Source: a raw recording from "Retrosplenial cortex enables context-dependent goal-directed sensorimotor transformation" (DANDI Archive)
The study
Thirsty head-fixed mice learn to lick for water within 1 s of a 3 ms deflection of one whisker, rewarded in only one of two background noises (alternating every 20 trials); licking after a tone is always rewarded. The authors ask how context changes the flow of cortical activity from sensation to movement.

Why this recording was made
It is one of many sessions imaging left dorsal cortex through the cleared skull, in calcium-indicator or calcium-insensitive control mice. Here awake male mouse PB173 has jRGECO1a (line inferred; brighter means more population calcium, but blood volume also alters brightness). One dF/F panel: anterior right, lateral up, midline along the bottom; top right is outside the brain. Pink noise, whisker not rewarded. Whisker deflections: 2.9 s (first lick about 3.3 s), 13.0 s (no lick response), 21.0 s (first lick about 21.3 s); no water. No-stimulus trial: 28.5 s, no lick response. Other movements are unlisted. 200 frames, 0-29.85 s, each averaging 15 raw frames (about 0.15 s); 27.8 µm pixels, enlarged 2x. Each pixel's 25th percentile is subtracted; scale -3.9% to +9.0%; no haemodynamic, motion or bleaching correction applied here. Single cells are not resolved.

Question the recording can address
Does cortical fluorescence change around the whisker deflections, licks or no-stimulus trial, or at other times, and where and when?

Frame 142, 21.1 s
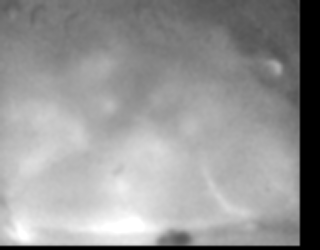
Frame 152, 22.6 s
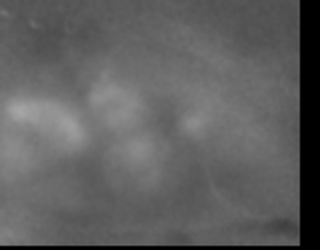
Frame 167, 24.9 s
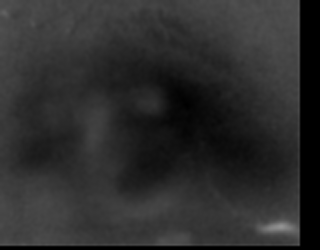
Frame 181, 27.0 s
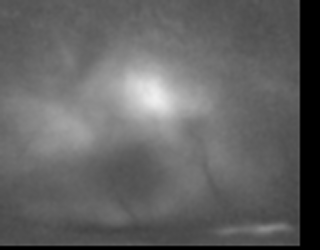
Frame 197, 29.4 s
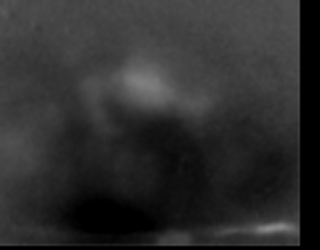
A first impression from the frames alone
Posterior cortex goes trough, peak, trough in three consecutive frames. Seen: territory at or below the -3.9% floor at 25.2 s rises to 5-6% near 25.4 s and is back at the floor at 25.5 s; similar single-frame dips and rebounds occur at 1.8-2.0 s and 10.7-10.8 s. Established: blood volume is too slow for this, and transgenic jRGECO1a can decay within about 0.15 s. Inference: synchronous pause-burst-pause cycles at a few Hz, averaged and partly aliased by 0.15 s frames, so the real swing is probably larger. The clipped floor also hides the depth.

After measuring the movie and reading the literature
Fast dip-peak-dip of activity in back cortex
Once in 30 seconds, the back of an awake mouse's cortex went dark, bright and dark again within half a second, probably a brief shared pause and burst of nerve cells, resembling a slow rhythm already described in resting mice.

What cannot be tested comes first: without raw 100 Hz frames, video or a blood channel, neither a rhythm nor its cause is shown.

At about 25.2 s, nearly four seconds after the last listed lick, most of this mouse's left dorsal cortex goes dark for one 0.15 s frame. Visual and medial posterior cortex then lights up for one frame and goes dark again. The core reads 0.0, -3.9, +5.3, -3.2, +1.6% over frames 168-172. The full sequence with all swings above 3% occurs once in the clip. The first trough also includes frontal and jaw cortex; only what follows is mainly posterior. Successive reversals exceed surrogates in posteromedial and visual regions, but not in the retrosplenial region alone (p=0.097).

A lamp or camera fault is unlikely: outside the brain the signal moves less than 0.2%. Movement is harder to dismiss, since a midline vessel streak steps up at frame 170, but it stays up when cortex falls again. Reversals above 2% occur in 3 of 4 other jRGECO1a movies and 0 of 1 control. Stricter runs occur in 2 of 4. Scaled to its own variability the control has two reversals, as many as this mouse's second movie, so the control contrast is weaker than the raw count suggests. Once smooth gradients are removed, control maps match poorly (-0.21, 0.32) and jRGECO1a relatives better (0.43-0.83 in size).

Averaging cannot invent a two-sided swing, but it can distort its frequency. Alternation every frame fits about 3.3 Hz; a 5 Hz rhythm would be cut to 30% and appear at 1.67 Hz. With a 150 ms half-decay, the last fall implies decay toward about -12%, so near-silence after the burst is an inference.

I favour a brief 3-4 Hz population bout (60%) over one pause with rebound (27%), and the data barely separate them. A quiet state is not established: frontal activity is low at this clip's reversals, posterior activity is not clearly so, and neither is in PB176. Fast reversals also occur in jaw cortex of another mouse, so they are not exclusively posterior.

The source passages searched do not report this. The nearest result is spontaneous 5-Hz bouts in visual cortex with similar retrosplenial oscillations (PMC12894671); 3-6 Hz calcium power during tasks is also known (PMC7758730). What remains new is one visible cycle in jRGECO1a with a near-global start, seen once, and two relatives do not start that way. Real, probably neuronal, and of a known kind.

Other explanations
1. One awake down-state, rebound burst and post-burst silence, without rhythm: about 27%. For: near-global first trough; frames 13 and 72 are single dip-rebounds; only 1.5 cycles. Against: clustering of reversals and runs beyond surrogates. 0.15 s means cannot separate it firmly from the lead.
2. Movement or blood: about 6%. For: midline streak steps +2.5 at frame 170; streak and posterior changes correlate r=0.49; the control has single-frame posterior changes up to 2.4%, with raw map similarity 0.39 and 0.76 to frame 170, falling to -0.21 and 0.32 once gradients are removed. Against: streak stays up at 171; control maps follow vessels and the corner; no >2% reversal. A contribution at frame 169 is not excluded.
3. Interictal-like transgene event: about 4%. For: brief, large. Against: PMC5604087 describes large positive flashes >10%, typically absent in visual cortex; here troughs are as prominent.
4. Illumination, timing or readout fault: about 2%. Against: outside ROI <0.2%, patchy changing shapes.
5. Unlisted visual event: about 1%, untestable.

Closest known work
Nearest: PMC12894671 (opened, passages): spontaneous 5-Hz bouts in V1 and similar retrosplenial oscillations in awake head-fixed mice, spontaneous median 540 ms, depolarisation then hyperpolarisation. Same: areas, brevity, alternation. Differs: voltage imaging, untrained mice, 5 Hz (our alternation fits about 3.3 Hz).
PMC7758730 (opened, passages): widefield GCaMP in tasks; 3-6 Hz power in visual, retrosplenial and somatomotor cortex falls with engagement; coherent with spiking to about 8 Hz. Same: calcium widefield, task, frequency class. Differs: spectral averages, global effect.
Left as new: one visible large cycle in jRGECO1a with a near-global first trough, n=1.
PMC6181368 (opened, passages): Thy1-jRGECO1a half-decay 110-180 ms. PMC5604087 (opened, passages): epileptiform flashes, differ in polarity and location. PMC8018737, PMC10790627: abstracts only; experience-induced 4-8 Hz visual oscillations.

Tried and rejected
Brightness fault (outside ROI). Repeated or frozen frame: none. Displacement as main cause: small shifts, though one noisy 0.7 px estimate. Noise: size and surrogates. My first claim that reversals fit a quiet state: withdrawn, since circular-shift tests support it only for frontal level in main, not in PB176. A 5 Hz frequency: disfavoured. Clean absence in the control: holds only for the absolute threshold.
Processing: 15-frame box averaging attenuates fast signals and can alias 4-8 Hz to lower apparent rates, so frequency and cycle count are unreliable. A per-pixel percentile subtraction is constant in time and cannot create a reversal. Floor clipping makes trough depth a minimum. The excerpt was picked by eye.

